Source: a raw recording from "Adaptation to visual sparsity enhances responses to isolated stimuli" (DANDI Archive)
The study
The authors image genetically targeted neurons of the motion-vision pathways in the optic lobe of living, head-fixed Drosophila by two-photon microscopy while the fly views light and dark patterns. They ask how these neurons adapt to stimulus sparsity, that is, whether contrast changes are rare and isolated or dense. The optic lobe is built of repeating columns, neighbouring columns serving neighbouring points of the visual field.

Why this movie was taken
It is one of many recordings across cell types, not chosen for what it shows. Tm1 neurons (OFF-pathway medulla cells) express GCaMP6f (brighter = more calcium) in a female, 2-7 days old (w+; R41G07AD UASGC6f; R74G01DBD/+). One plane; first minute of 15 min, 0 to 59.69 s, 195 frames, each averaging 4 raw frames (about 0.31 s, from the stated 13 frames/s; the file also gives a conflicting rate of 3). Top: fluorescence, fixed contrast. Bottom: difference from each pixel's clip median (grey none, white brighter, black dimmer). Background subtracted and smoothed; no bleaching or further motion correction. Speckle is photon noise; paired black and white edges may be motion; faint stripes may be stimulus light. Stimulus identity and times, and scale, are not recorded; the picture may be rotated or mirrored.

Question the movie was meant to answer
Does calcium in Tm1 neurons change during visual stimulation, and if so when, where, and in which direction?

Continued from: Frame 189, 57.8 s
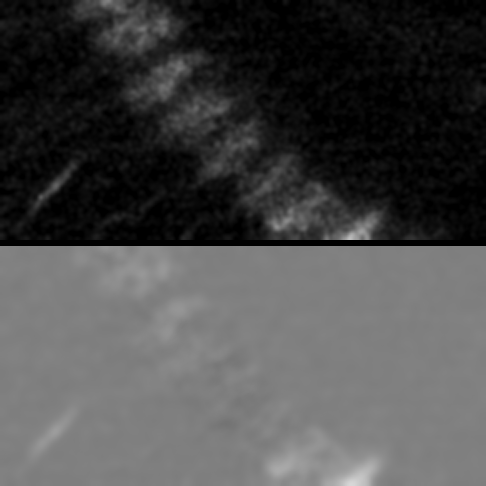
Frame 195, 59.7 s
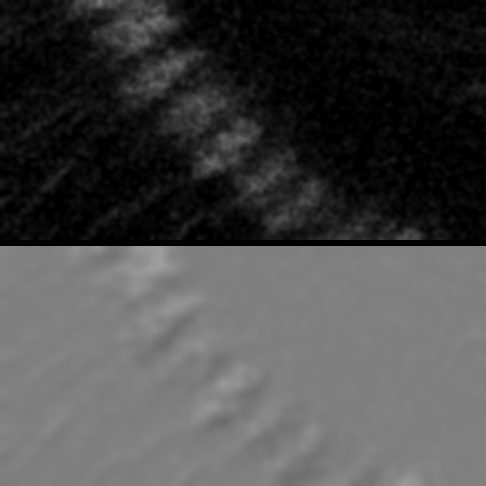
The Tm1 terminals finished the weak sweep at the far edge, were driven in a few separate columns, and then returned close to rest. The eighth arbor fell from about three times rest at 57.8 s to little over one and a half by 58.5 s and cleared by 58.8 s. The seventh faded more slowly, while the fourth rose by about half its resting fluorescence at 58.2 to 58.8 s, with the fifth and sixth near their medians. The fourth lies behind the front that had already passed, so this rise was a separate response of one column.

The lone axon faded by 58.8 s. The axon that leads to the fourth arbor, visible at 45.8 s, is a different one and stayed dim here, so the lone axon's terminal is still probably out of plane.

The probable ninth arbor flashed at 59.1 s, about 2.5 s after its previous response, and fell to under a tenth of that peak within 0.6 s; the tissue had hardly shifted, so this was probably calcium. Brief local darkening may have driven these columns through L2, but spontaneous activity remains possible. Now mainly paired movement edges remain, with a weak rise in the second arbor.

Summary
Tm1 neurons relay local darkening from the medulla to the lobula, mainly from L2 input, and their terminals supply T5 cells (PMC6338461). The row of arbors, probably lobula terminals of successive columns, rested at low calcium, interrupted by brief rises.

- Strong sweeps: Calcium spread from the first arbor to the eighth at 19.7-20.3 s and 44.0-44.6 s, and in the opposite order at 24.6-25.5 s and 49.2-49.8 s, with most arbors reaching three to six times rest. Each crossing took about 0.6-0.9 s, and calcium fell behind the front.
- Weaker sweeps: The same orders recurred at 7.7-8.3 s, 32.3-33.2 s and 56.6-57.5 s (first to eighth) and more faintly at 12.6-13.2 s and 36.9-37.5 s (reverse). Moving edges relayed column by column are the likeliest cause of both kinds.
- Local responses: Single columns or small groups rose at 0.0, 4.6-5.2, 16.0, 21.2-22.5, 33.8, 45.2-48.6 and 50.5-55.4 s and in the fourth arbor at 58.2-58.8 s; a ninth arbor at the field's edge flashed repeatedly, about every 2 s from 49 s on.
- Rest: Most columns stayed near their medians at 9.5-12.3, 16.9-19.4, 26.8-31.7 and 37.8-43.7 s.

Axons often brightened with their terminals. Clearance took from about 0.3 s to 2 s, probably by Ca²⁺ extrusion and buffering, with GCaMP6f adding lag.

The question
The movie largely answers it. Calcium clearly changes, and the direction is up; when the same tissue is followed, the rises far exceed anything movement produces, and no arbor falls convincingly below rest. "Where" is in successive terminals and their axons, or in separate columns. "When" is a repeating schedule: a forward sweep, a reverse one about 5 s later, the pair alternating between weak and strong, with a full cycle of about 24.5 s. Tm1 terminals of a second fly, recorded from the same starting point, swept in the same orders at nearly the same times (for example 19.7, 25.5, 44.0 and 49.8 s). That two flies share a schedule is strong, though indirect, evidence that the sweeps are visually driven. The scattered single-column responses have no such support. Without stimulus identity, the movie cannot separate OFF from ON responses or test adaptation to sparsity.

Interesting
1. Most columns responded in both directions, so Tm1 may carry local darkening without direction preference, leaving direction to T5. I am confident of the order and its repetition, less so of the stimulus. Moving edges of both polarities in known directions, with stimulus times logged, would test it.

2. Weak and strong sweep pairs alternate. In other work Tm1 terminals responded to dark bars but not to bright ones (PMC8371135), so the weak pairs may be lower contrast, a small remainder of the other polarity, or an adapted response. Confidence in the alternation is high for strong against weak, low for the cause. Aligning these traces to the stimulus file would settle it.

3. One axon flashed at 46.5-46.8 s and 57.8-58.2 s with no terminal in view brightening alongside, while others rose with their own arbors. Its terminal probably lies out of plane. I am confident of the co-activation, not of any order between axon and terminal. Single-cell labelling with faster volumetric imaging would help.

